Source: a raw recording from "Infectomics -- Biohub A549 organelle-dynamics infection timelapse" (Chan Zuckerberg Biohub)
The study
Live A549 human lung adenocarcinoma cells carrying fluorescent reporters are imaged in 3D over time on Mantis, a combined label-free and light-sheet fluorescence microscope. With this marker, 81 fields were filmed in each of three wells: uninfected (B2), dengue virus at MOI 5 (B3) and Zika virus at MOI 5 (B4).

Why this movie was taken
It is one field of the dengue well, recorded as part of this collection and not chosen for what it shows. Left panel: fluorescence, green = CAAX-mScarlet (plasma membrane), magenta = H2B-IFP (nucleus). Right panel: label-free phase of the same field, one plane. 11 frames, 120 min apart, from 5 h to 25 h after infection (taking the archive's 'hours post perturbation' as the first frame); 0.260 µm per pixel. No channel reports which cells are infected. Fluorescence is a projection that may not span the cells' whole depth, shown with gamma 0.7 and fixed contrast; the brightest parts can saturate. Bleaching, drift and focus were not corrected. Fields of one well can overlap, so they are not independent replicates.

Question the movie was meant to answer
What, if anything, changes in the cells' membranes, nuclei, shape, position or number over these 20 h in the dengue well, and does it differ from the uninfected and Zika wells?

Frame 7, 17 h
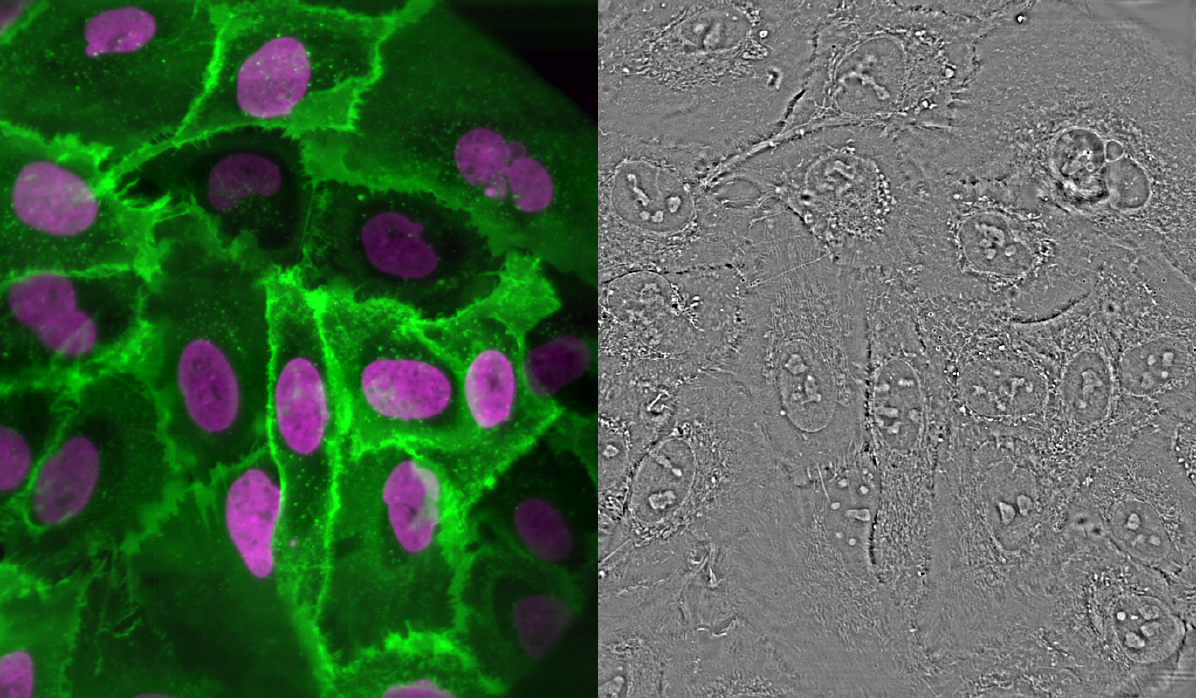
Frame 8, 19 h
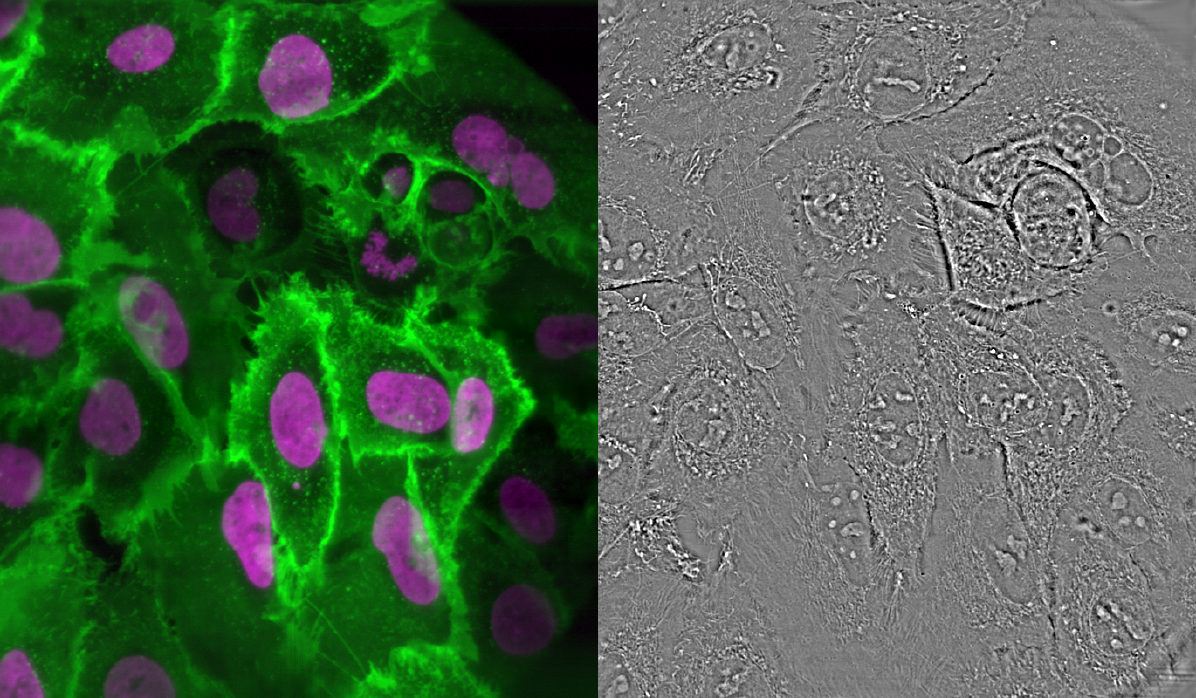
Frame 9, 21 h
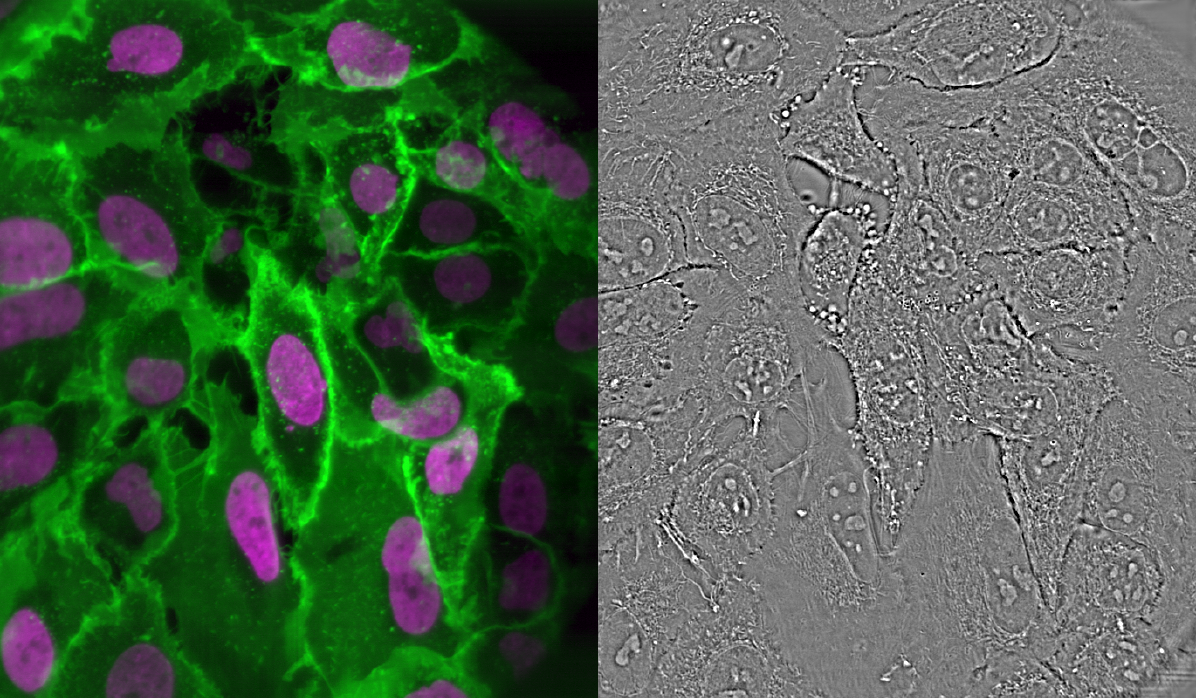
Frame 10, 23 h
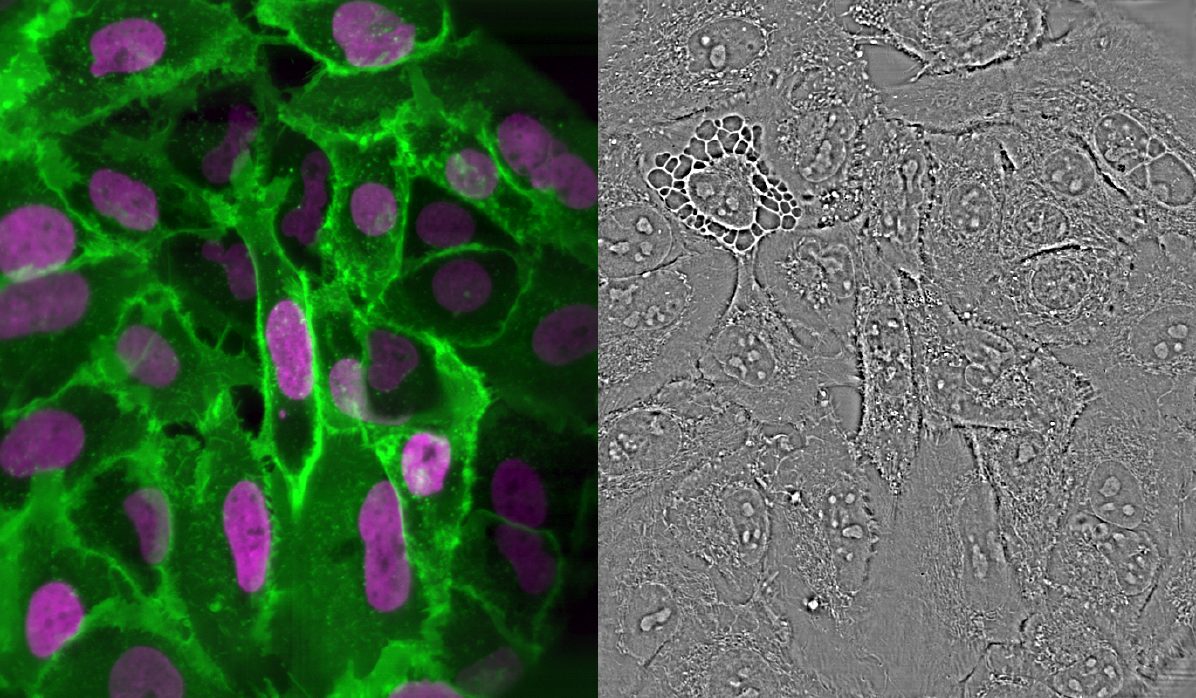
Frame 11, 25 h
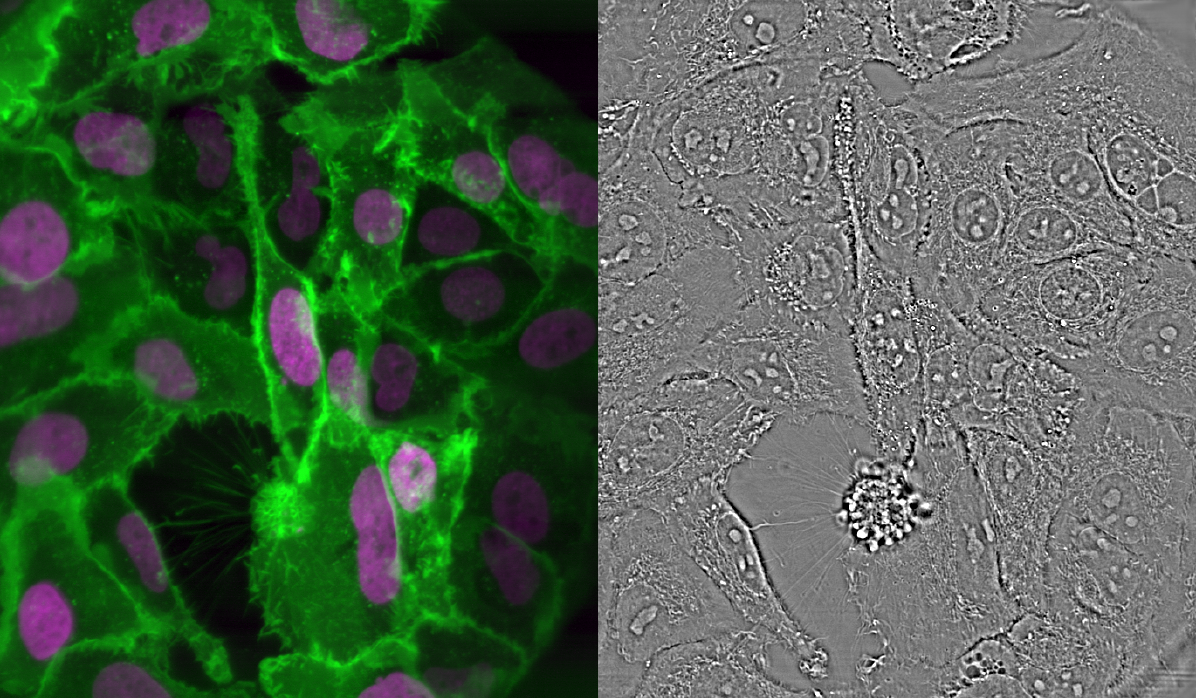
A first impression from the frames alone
Crescent nucleus curved around a rounded, dim cell: possible cell-in-cell or overriding event. At 19 h the neighbour has a smooth, oval, bright nucleus. At 21 h the nucleus curves as a crescent around a rounded dark area holding a dim lobed nucleus. At 23-25 h the nucleus is smaller and dimmer at one side of that area, with a faint signal continuing around its edge at 23 h. The notes treat this as bending by a neighbour. A crescent host nucleus pushed aside by a rounded inner cell is a known feature of entotic cell-in-cell structures, and a post-mitotic cell entering a neighbour has been described in other epithelial cells. Inference only: a cell pushing over or under its neighbour would look the same in projection. The fall in visible H2B also needs explaining by stretching, moving out of depth, or loss.

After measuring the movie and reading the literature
A bright nucleus bends around a neighbouring cell
In one pair of cells in one movie, a bright nucleus went from oval to crescent beside a dimly labelled cell that had probably just divided, and most of its DNA-marker signal left the projected image; crowding and overlap fit better than one cell swallowing the other, but the side view that would settle it is not available.

What cannot be tested comes first: whether one cell encloses the other needs xz and yz sections, and whether DNA is lost needs full-depth H2B. These files hold only a projection, which may itself produce both the missing half of the nucleus and the fall in signal.

The observation holds, for one nucleus in one of six movies. It is oval at 17-19 h, crescent at 21 h, and at 23-25 h a bent body with a faint tail around a dark hollow holding a dim, lobed nucleus. Solidity falls from 0.98 to 0.66 at 23 h, visible area halves and visible H2B falls 73%, at every threshold tried. Four other bright nuclei change by -24% to +12%.

The dim nucleus probably came from a division. A dim cell just above shows condensed chromosomes at 19 h, and two dim nuclei with about half its H2B each lie nearby at 21 h. The link spans a 2 h gap. The lobed nucleus is still about 16 µm from the bite at 21 h.

Is it inside its neighbour? Published entosis in attached cells shows a round inner cell in a large vacuole. Here the hollow is angular, opens at 25 h, and its cell spreads, with no vacuole. CAAX over the hollow (32-42) is lower than over the host nucleus before the event (50-58), and a visible overlap elsewhere raises CAAX at least twofold. But the daughters are brighter than their parent was over its nucleus, so a thin or out-of-depth host layer is not excluded.

Partial overlap is visible at 21 h, over a third of the lobed nucleus, but hardly at 23-25 h. The blurred concave edge is real but common in concave nuclei, so it does not show tilt. The strongest caution is an uninfected nucleus that forms a similar crescent with no second cell visible, loses half of its visible H2B, regains it and divides. Crescent shape and lost signal are thus signs neither of engulfment nor of dengue.

The best explanation is a post-mitotic cell spreading against and partly over or under a neighbour (about 65%); early entosis remains possible (about 15%). The nearest paper opened is Durgan and colleagues on mitosis-driven entosis (PMC5505699), where internalisation is documented. What is left as new is one unproven A549 example, so the interest is low.

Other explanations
1. Early or partial entosis after mitosis: about 15%. For: crescent host nucleus, probable recent division, bright CAAX rim on three sides at 23 h. Against: angular then spreading cell, no vacuole, open side at 25 h; the hollow is darker than the host over its nucleus before the event, whereas a visible overlap elsewhere raises CAAX 2.0-2.5 fold over 3 measurements of one bright nucleus. Enclosure is not excluded: a host sheet out of depth or very thin would pass this test.
2. Side-by-side dent without overlap: about 12%. For: hollow dark, little overlap visible at 23-25 h. Against: visible H2B falls 73%.
3. The host's own perinuclear mass or a cell-cycle shape change: about 7%. For: the uninfected nucleus does this with no visible second cell; at 21 h the lobed nucleus is not yet in the bite. Against: the other nucleus occupies the hollow at 23 and 25 h.
4. Real DNA loss or a different nucleus at 23 h: about 1%. Against: bent body and tail persist, no fragments.
5. Dengue effect: no support. n = 1, similar shapes in uninfected cells, no infection reporter.

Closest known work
Nearest: PMC5505699 (passages opened): mitotic or just-divided cells enter adherent neighbours, including in MCF7 and HCT116. Same: probable daughter beside the host. Differs: internalisation is documented there, for example by confocal imaging and 3D electron microscopy; it is not shown here.
PMC5624876 (passages opened): entosis in adherent A431 and MCF7; round inner cell in a large vacuole, crescent host nucleus. Differs: no vacuole, spreading cell here.
PMC10338514 (passages opened): inward nuclear deformations in late G2 and prophase; a lead for the uninfected nucleus.
PMC10907354, PMC7563411 (abstracts only): crescent host nucleus as an entosis feature.
Left as new: only one further example, in A549, of a nucleus bent beside a probable post-mitotic cell; no new mechanism.

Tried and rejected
Bleaching or focus: 4 references change by -24% to +12%. Threshold: same fall at four thresholds. Faint H2B in the hollow at 23 h (17-18 against 6) as proof of nucleus beneath: rejected, blur from the tail could give it. Soft edge as proof of overlap: rejected, it is common in concave nuclei. Discarded: the automatic edge of the host at 19 h (merged nuclei), field_B_2_000003 frame 6 (mask filled the field), the hand line at 23 h left (ran into a neighbour), and tracker output that jumped between nuclei. Concavity counts per movie include touching nuclei and were not compared between wells. My first version claimed that no host membrane covers the hollow in the projected depth and called the soft edge evidence of tilt; both are narrowed here.

